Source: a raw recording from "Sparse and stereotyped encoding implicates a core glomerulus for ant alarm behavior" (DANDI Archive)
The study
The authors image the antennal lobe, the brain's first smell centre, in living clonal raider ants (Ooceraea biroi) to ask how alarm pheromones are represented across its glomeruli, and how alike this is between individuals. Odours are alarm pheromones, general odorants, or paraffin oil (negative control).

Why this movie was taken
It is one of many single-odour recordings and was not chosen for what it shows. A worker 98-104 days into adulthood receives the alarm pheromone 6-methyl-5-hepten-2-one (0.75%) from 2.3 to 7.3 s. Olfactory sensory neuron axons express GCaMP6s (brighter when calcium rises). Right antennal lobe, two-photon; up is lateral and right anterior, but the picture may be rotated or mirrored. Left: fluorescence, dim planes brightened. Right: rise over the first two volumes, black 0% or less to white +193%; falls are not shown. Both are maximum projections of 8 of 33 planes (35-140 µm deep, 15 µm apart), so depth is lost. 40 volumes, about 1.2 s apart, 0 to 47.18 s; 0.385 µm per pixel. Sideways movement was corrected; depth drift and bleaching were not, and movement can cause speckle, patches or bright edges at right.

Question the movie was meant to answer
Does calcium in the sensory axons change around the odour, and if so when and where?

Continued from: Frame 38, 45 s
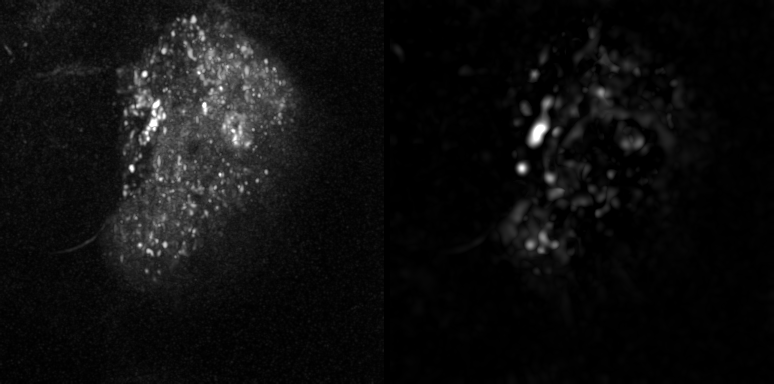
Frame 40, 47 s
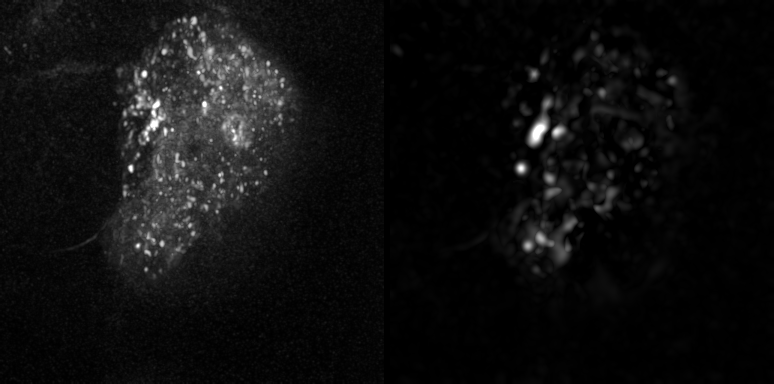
The recording ends with the lobe probably still making small shifts or tilts, and almost 40 s after the alarm pheromone ended the sensory axons show no clear odour-locked calcium response. The bands arching around the middle break up over two volumes, leaving one short segment, while the narrow-end patch loses its fibre-side part and then spreads inward. The ring-shaped glomerulus away from the fibres nearly loses its rounded rise at 46 s and only faintly regains it.

The inner spot beside the fibre-side cluster brightens steadily over both volumes while the cluster and the isolated spot barely change. Spontaneous calcium in a few axons could do this, but so could a local tilt.

Across the movie, the isolated spot has climbed in fits and starts since the odour began, to about 2.5 times its starting brightness, while the bright spot where the outside fibre meets the lobe has faded to about a third. Opposite one-way trends like these suggest slow drift in depth beneath the swings. No glomerulus brightens as a whole around the odour, so this recording gives no convincing evidence of recruited glomeruli, but a weak response, or one between the planes shown, could have been missed beneath the movement.

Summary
Olfactory sensory neurons carry odour signals from the antenna into the antennal lobe, where, in insects generally, axons sharing a receptor converge on a glomerulus. GCaMP6s here reports calcium in those axons. At 0 s the lobe is at rest, with ring-like axon shells probably marking glomeruli. At 2 s, as the alarm pheromone valve opens, brief rises appear in the narrower half, but they mostly vanish within one volume. One punctum brightens from 4 s, nearly doubles by 7 s, then fades slowly.

The larger changes come after the odour. From 10 s, rises spread and shrink while fibres outside the lobe come and go and glomerular outlines sharpen or blur, so the tissue is probably swinging in depth. It also seems to drift one way: the bright spot where the outside fibre meets the lobe fades to a third, and the central ring loses its outline by 21 s. A compact site on the fibre-side edge brightens at 15 s, collapses and flares repeatedly, and is strongest in the lobe from 25 to 29 s and again late in the movie. It stays bright at 47 s, almost 40 s after odour offset.

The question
The movie answers partly: it shows no convincing odour-locked calcium rise in the sensory axons, but cannot rule one out. In another ant given a related alarm pheromone at 48%, whole glomeruli began to brighten at about 6 s, reached 1.5 to 1.8 times baseline and decayed over tens of seconds. Nothing here does that: the ring-shaped glomerulus away from the fibres, taken whole, never rises by 20%. Two small candidates remain, the punctum at 4 to 12 s and the brightest spot of the chain in the narrower half, raised from 10 s and faded by 34 s; drift could produce both. From 15 s the fibre-side rise and the ring-shaped glomerulus's rise go up and down together (rank correlation 0.8 after removing the slow trend) while that glomerulus's rim dims (about −0.65), which favours movement. A weak, inhibitory or unsampled response could be missed, and one trial without its paraffin oil control cannot show that the pheromone is ineffective.

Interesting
1. The fibre-side site and an isolated spot toward the narrow end end the movie bright; the isolated spot climbs from the odour onward to 2.5 times its start. They could be axons with slow calcium, or bright structures gradually drifting into the sampled planes. In this ant's 4-methyl-3-hexanol trial, which drifted less, neither site stays raised, which fits either reading. I favour displacement, with low confidence. Co-expressing a calcium-insensitive red protein and registering all planes in three dimensions would separate these.

2. The lobe departs further from its starting level after the odour than before it. Alarm pheromone might trigger muscle contractions or struggling, but the first jump is already there as the valve opens and only about two seconds of baseline were recorded, so confidence is very low. Filming the body during pheromone and paraffin oil trials, with longer baselines, would test this.

3. Some glomeruli look like bright shells around dim cores, suggesting that sensory terminals occupy the rim while other neurons fill the core. In honeybees, stained sensory axons branch mainly in the outer regions of glomeruli (PMC4148592). I am moderately sure of the outline, less of its cause, because depth is projected. Synaptic and projection-neuron staining, imaged at high resolution, would show who occupies each zone.

